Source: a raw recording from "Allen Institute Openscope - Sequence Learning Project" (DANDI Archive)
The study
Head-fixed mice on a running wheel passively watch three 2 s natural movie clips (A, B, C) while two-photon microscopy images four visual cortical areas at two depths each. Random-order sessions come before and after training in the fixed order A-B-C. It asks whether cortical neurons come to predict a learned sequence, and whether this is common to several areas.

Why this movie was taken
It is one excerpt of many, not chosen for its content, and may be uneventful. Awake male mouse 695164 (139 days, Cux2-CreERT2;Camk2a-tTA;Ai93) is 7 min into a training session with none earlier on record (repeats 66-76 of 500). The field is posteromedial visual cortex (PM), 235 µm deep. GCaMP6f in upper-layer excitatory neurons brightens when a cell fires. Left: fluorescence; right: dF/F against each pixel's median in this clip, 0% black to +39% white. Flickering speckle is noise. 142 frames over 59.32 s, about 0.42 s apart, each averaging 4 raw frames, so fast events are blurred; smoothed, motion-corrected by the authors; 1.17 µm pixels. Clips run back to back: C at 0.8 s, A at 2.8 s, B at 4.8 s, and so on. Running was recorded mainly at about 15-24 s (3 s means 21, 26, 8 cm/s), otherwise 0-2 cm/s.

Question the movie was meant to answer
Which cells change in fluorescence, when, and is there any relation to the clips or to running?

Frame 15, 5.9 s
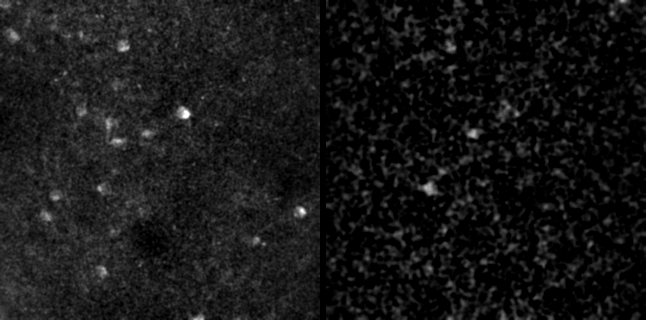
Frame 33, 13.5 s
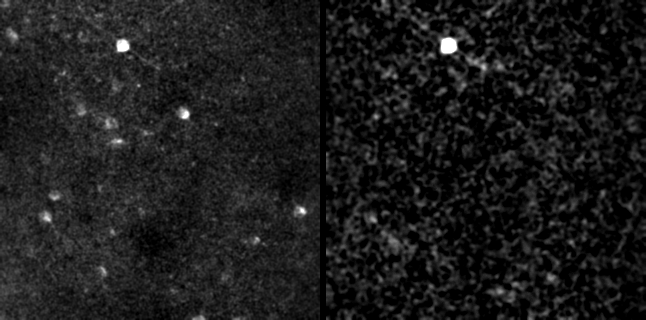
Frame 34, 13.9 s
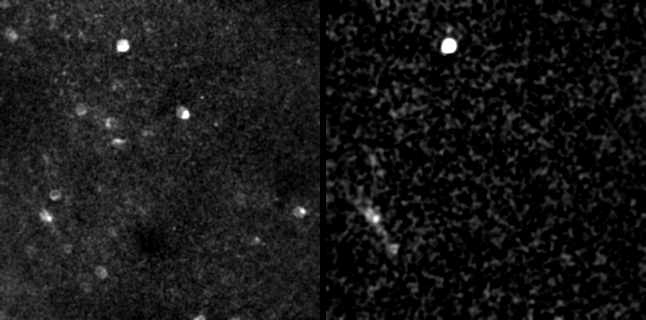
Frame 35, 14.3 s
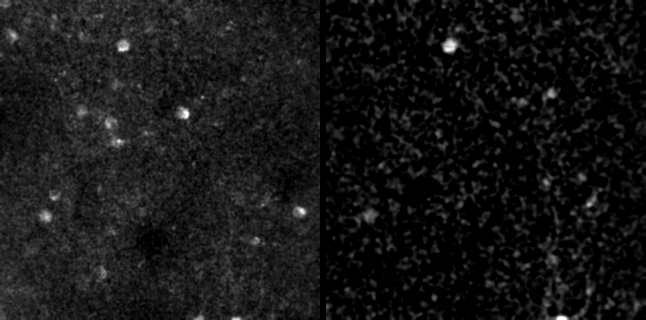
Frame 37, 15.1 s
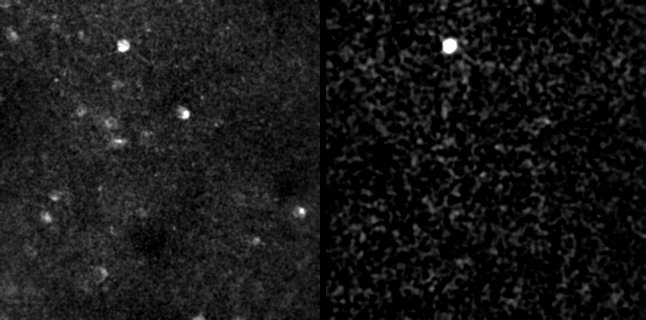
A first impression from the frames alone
One burst per clip, at a latency that may differ for A, B and C. The notes dismissed this cell because it fires in all three clips, but its bursts fall at similar delays within each clip. From the noted times: A about 1.7, 1.7, 1.6 and 1.7 s (10.5, 34.5, 40.4, 58.5 s); B about 1.1-1.5, 1.1-1.5, 1.4 and 1.3-1.7 s (5.9-6.3, 29.9-30.3, 36.2, 42.1-42.5 s); C about 0.8, 1.2 and 1.1 s (7.6, 32.0, 37.9 s). From 29.9 to 42.1 s it bursts in seven consecutive clips. The gaps are uneven and partly repeat: C to A about 2.5 s twice, A to B about 1.7 s twice. A free-running 2 s rhythm would give even gaps, so a feature at a different time in each clip, or a time-in-clip signal, fits better (inference). A moderate signal at 38.7 s, late in C, does not fit neatly, and the cell misses many clips. The pattern was found after the fact, and 0.42 s frames blur onsets.

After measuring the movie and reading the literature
One neuron fires mid-to-late in each clip
In a mouse watching three short film clips over and over, one cortical neuron answered only 11 of 29 showings, each time with a single burst in the middle or late part of the clip and latest in clip A, and its only four bursts in two later sessions also fell mid-to-late in the clip, though too few to show that the delay differs between clips.

What came out against the finding comes first. Whether the delay differs between clips could be tested outside this movie on only four events, and they do not support it over one delay shared by all clips (RMS error 0.182 s clip-specific, 0.145 s common). The clip-dependent delay is thus seen in one movie, in one cell, on 11 events chosen after looking.

Within that movie the observation is sound. A soma left of centre brightens in 11 of 29 complete showings, once per clip, with no motion, saturation or repeated frame to explain it. First bright frames come 0.95-1.26 s into B, 0.77-1.16 s into C and 1.57-1.71 s into A. All four A bursts are later than all seven others (p = 0.003), while B and C are not reliably different. Simulated bursts with one common delay, put through the real frame averaging, almost never gave this separation. The 38.7 s signal is the tail of a C burst.

Locking to clip time is better supported. The same soma was found in two later movies of this mouse. It fired four times above 3 SD, one of them weakly, at B 1.29, A 1.40, C 1.15 and C 1.04 s. Latencies from all main-movie events place these three bouts better than random shifts do (p = 0.002; common delay p = 0.010). Both held-out movies rank first of 142 shifts with clip-specific windows, although common windows score about as well. Of 18 other cells tested with refitted windows, one did comparably. A free-running rhythm, which the main movie alone could not reject (p = 0.16), is therefore unlikely.

The likeliest cause, inferred and untested, is a feature at a different moment in at least A versus B and C (65%). A response at a set time after any clip onset remains open (22%). Sequence prediction has little to support it: in random order the cell answered A after B, but only once.

The silent spells are uneven: responses form three runs (p = 0.0014, post hoc). A whole-cell gate is tempting, but in the later training session the cell answered two C clips and skipped the A and B between them, and other cells were not more active in its active spells. Running is not a strict off switch.

Sparse, well-timed, unreliable movie episodes are described in mouse V1 (PMC8397750), and most AM-PM neurons are movie-tuned with several fields (PMC10619982). This is one more example, in PM. All 500 repeats at the native rate, the random-order sessions and eye tracking would settle the delay and the gate.

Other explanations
Time since clip onset, the same for all clips: about 22%. For: smaller held-out RMS, and windows near 1.0-1.25 s do well in held-out movies. Against: A versus B/C in the main movie (4 of 4 after 7 of 7), and the lone A, which it misses by 0.41 s.

Learned sequence position or prediction: about 8%. Two random-order events (B then A) still fell mid-to-late in the clip, so C-before-A order is not necessary for an A response; n = 1 for A. The test needed (many random-order responses) cannot be run.

Free-running 2 s rhythm or chance: about 3%. The main movie alone did not reject it (p = 0.16 onset, 0.07 peak with three bouts shifted). The held-out bouts do (p = 0.002).

Clip-locked eye movements or arousal: about 2% as the sole cause; not testable here.

Running: does not explain the timing. The cell was silent at 12-29 s, which includes the run at about 15-24 s, yet fired twice in a session with running throughout (record). Not a strict off switch.

Motion, neuropil or display artefact: excluded. Frame averaging: excluded for the A delay.

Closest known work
Nearest: PMC8397750 (opened; Xia et al. 2021, mouse V1 L2/3, GCaMP6s, repeated natural movies over weeks). Same: sparse, precisely timed, stochastic episodes, several per neuron, timing stable and gain unstable. Differs: V1 not PM, and not three 2 s clips. Left as new: only this PM example, plus the clustering of responses into runs, which the passages I read do not describe.

PMC10619982 (opened; Purandare and Mehta 2023). 97% of AM-PM neurons movie-tuned, about 6 movie-fields per cell, visual-cortical tuning survives scrambling. Differs: spikes, 30 s movie, pooled AM-PM.

PMC8967903 (opened). Running often correlates with lower activity in PM; does not address timing.

PMC10849505 (opened). V1 sequence learning and temporal expectation; nearest to the prediction reading.

PMC7018721 (not opened, abstract). Sparse, variable natural-image responses in V1.

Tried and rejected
Held-out test of clip-specific against common latency: not in favour (RMS 0.182 versus 0.145 s).
2 s Rayleigh test in the main movie with bouts shifted: p = 0.16 onset, 0.07 peak; 1.5 s scores higher, because it also divides the 6 s cycle.
Interval repeat within the seven-clip run: p = 0.07 onset, 0.20 peak.
Small responses in silent clips: none clear.
B versus C: not established.
Whole-cell gate: contradicted in the later training session.
Field-wide activity as gate: not seen, 0.45 versus 0.81 SD.
Automatic ROI list: noisy, with many frame-wide events in the other movies; not used for cell claims.

